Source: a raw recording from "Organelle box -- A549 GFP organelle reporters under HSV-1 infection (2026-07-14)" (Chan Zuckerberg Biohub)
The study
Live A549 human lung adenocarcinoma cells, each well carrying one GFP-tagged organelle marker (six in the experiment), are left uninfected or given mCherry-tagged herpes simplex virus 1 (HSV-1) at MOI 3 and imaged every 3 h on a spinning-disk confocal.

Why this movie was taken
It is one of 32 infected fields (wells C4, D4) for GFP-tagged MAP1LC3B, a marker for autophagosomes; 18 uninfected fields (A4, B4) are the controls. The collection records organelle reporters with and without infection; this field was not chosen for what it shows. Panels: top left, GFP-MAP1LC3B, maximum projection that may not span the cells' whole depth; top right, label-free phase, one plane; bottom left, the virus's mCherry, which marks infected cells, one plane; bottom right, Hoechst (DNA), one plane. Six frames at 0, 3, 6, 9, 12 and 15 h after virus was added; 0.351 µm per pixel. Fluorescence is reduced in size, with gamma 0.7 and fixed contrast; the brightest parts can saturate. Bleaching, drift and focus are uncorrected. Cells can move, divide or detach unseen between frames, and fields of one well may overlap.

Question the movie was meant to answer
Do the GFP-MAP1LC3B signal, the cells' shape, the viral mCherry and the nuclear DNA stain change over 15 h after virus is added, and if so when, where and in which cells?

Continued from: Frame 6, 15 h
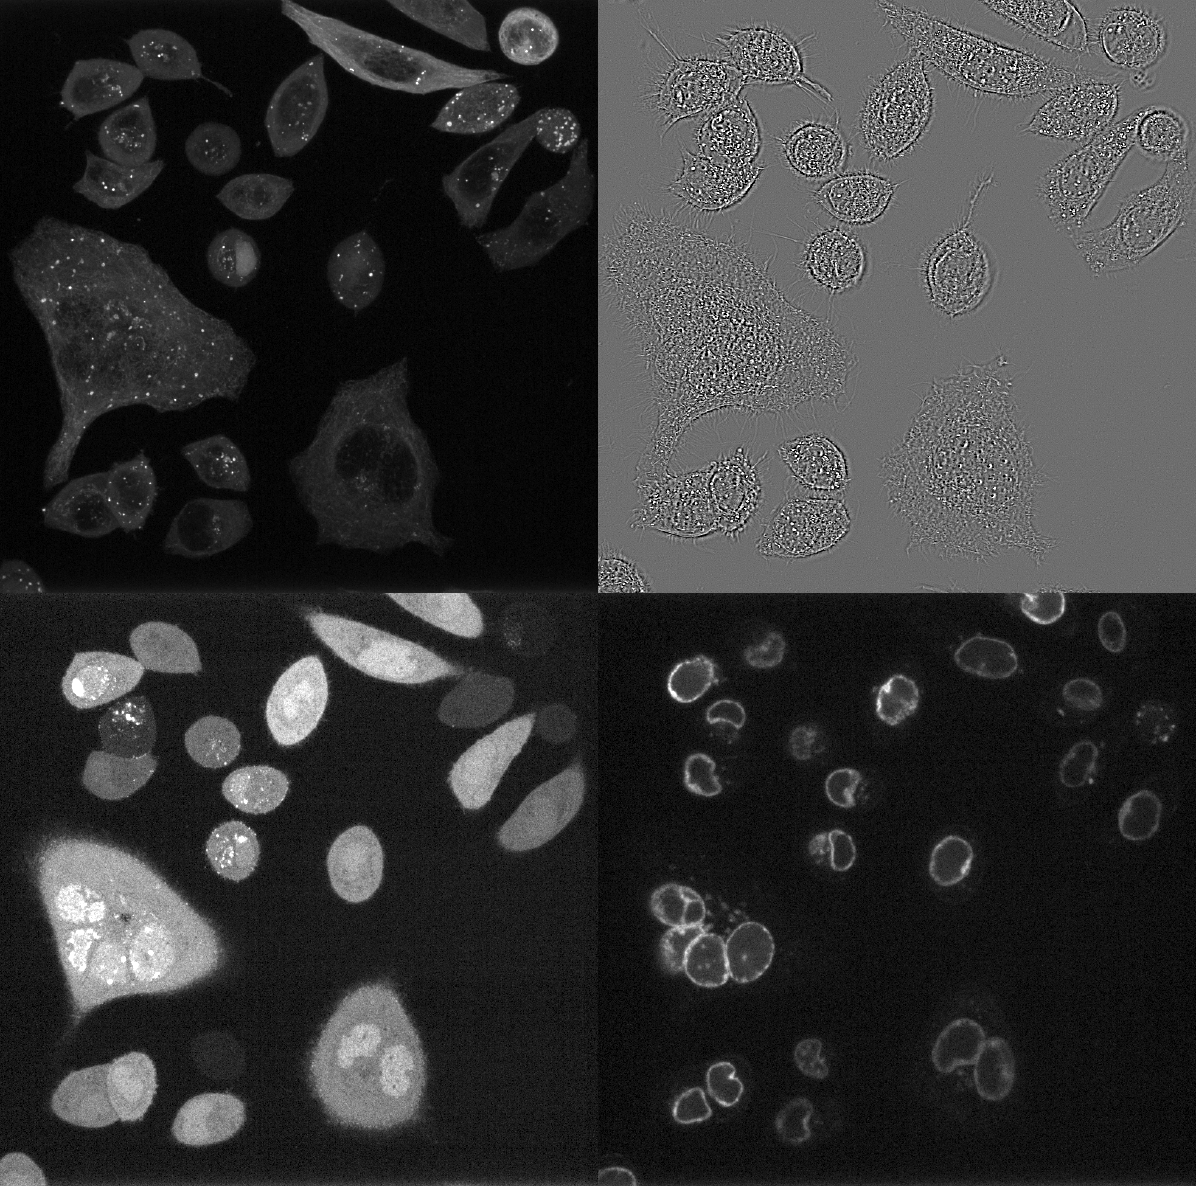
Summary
HSV-1 uses the A549 nucleus to copy its genome and make viral protein, while its ICP34.5 is known to restrain autophagy that infection can provoke. At 0 h the cells are spread, mCherry-negative and carry LC3B puncta over a diffuse pool. By 3 h many have contracted, leaving retraction fibres, with only a trace of mCherry in the isolated binucleate cell, and puncta fade in the largest cells. By 6 h about half express viral mCherry, many nuclei show Hoechst rims as if replication compartments had displaced chromatin, and two large cells have probably fused. From 9 to 15 h mCherry rises, enters nuclei and forms foci in some cells, while slower cells become positive. The isolated binucleate cell's nuclei together cover about 60% more area at 9 h than at 0 h. Diffuse LC3B dims by about 40% between 6 and 15 h, probably as host synthesis is shut off, while puncta persist and differ between cells. Most cells stay attached, without visible lysis.

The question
Largely answered for this field. Viral mCherry clearly changes: a trace in the isolated binucleate cell at 3 h, about half the cells at 6 h, and nearly all, unevenly, by 15 h. DNA clearly changes too: rims, beginning faintly at 3 h, are plain from 6 h, including in some cells before mCherry is visible, and stay absent from nearly all nuclei in two uninfected fields. Shape changes from 3 h: cell-covered area falls from 44% to 32% and stays near there, although single cells respread, whereas the uninfected fields spread and fill in. LC3B changes in two ways. The diffuse pool falls steadily after 6 h, in three infected fields by 28 to 40%, against 0 and 16% in two uninfected ones. Puncta per area fall by about 40% over 15 h, but fall similarly without virus, so that decline cannot be called viral, and puncta do not track viral load. Formation and clearance cannot be separated without a flux test, and it is not stated whether controls were mock-inoculated.

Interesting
1. Two neighbouring large cells, separate at 3 h, share one evenly mCherry-filled cytoplasm by 9 h, whereas the lower pair keeps a sharp mCherry step at 12 h. Early glycoprotein-driven fusion is likely; I am fairly confident of fusion, less of its cause. Test with a membrane dye, faster imaging and gB- or gH-blocking antibody.

2. Three rounded upper-right cells express mCherry last, at 15 h, after two of them gathered LC3B into large bright bodies at 9 h while still negative; the small lower cell, faint from 9 h, also keeps bright puncta. Autophagy might delay infection, or slow infection and stress might leave or raise LC3B bodies. Confidence is low with so few cells. Test by tracking across all fields, ATG5 knockout and an ICP34.5-deleted virus.

3. One small round cell moves diffuse LC3B into its Hoechst-rimmed nucleus between 12 and 15 h, and a cell in another infected field does the same. Infected glial cells were reported to form GFP-LC3B puncta in the cytoplasm but not in the nucleus (PMC12294389), so this diffuse entry is unlikely to be autophagosomes. Altered transport or a leaky nuclear envelope could cause it. Confidence in the location is high, in the cause low. Test with z-stacks, a lamin stain, unconjugated GFP and lipidation-deficient LC3B.

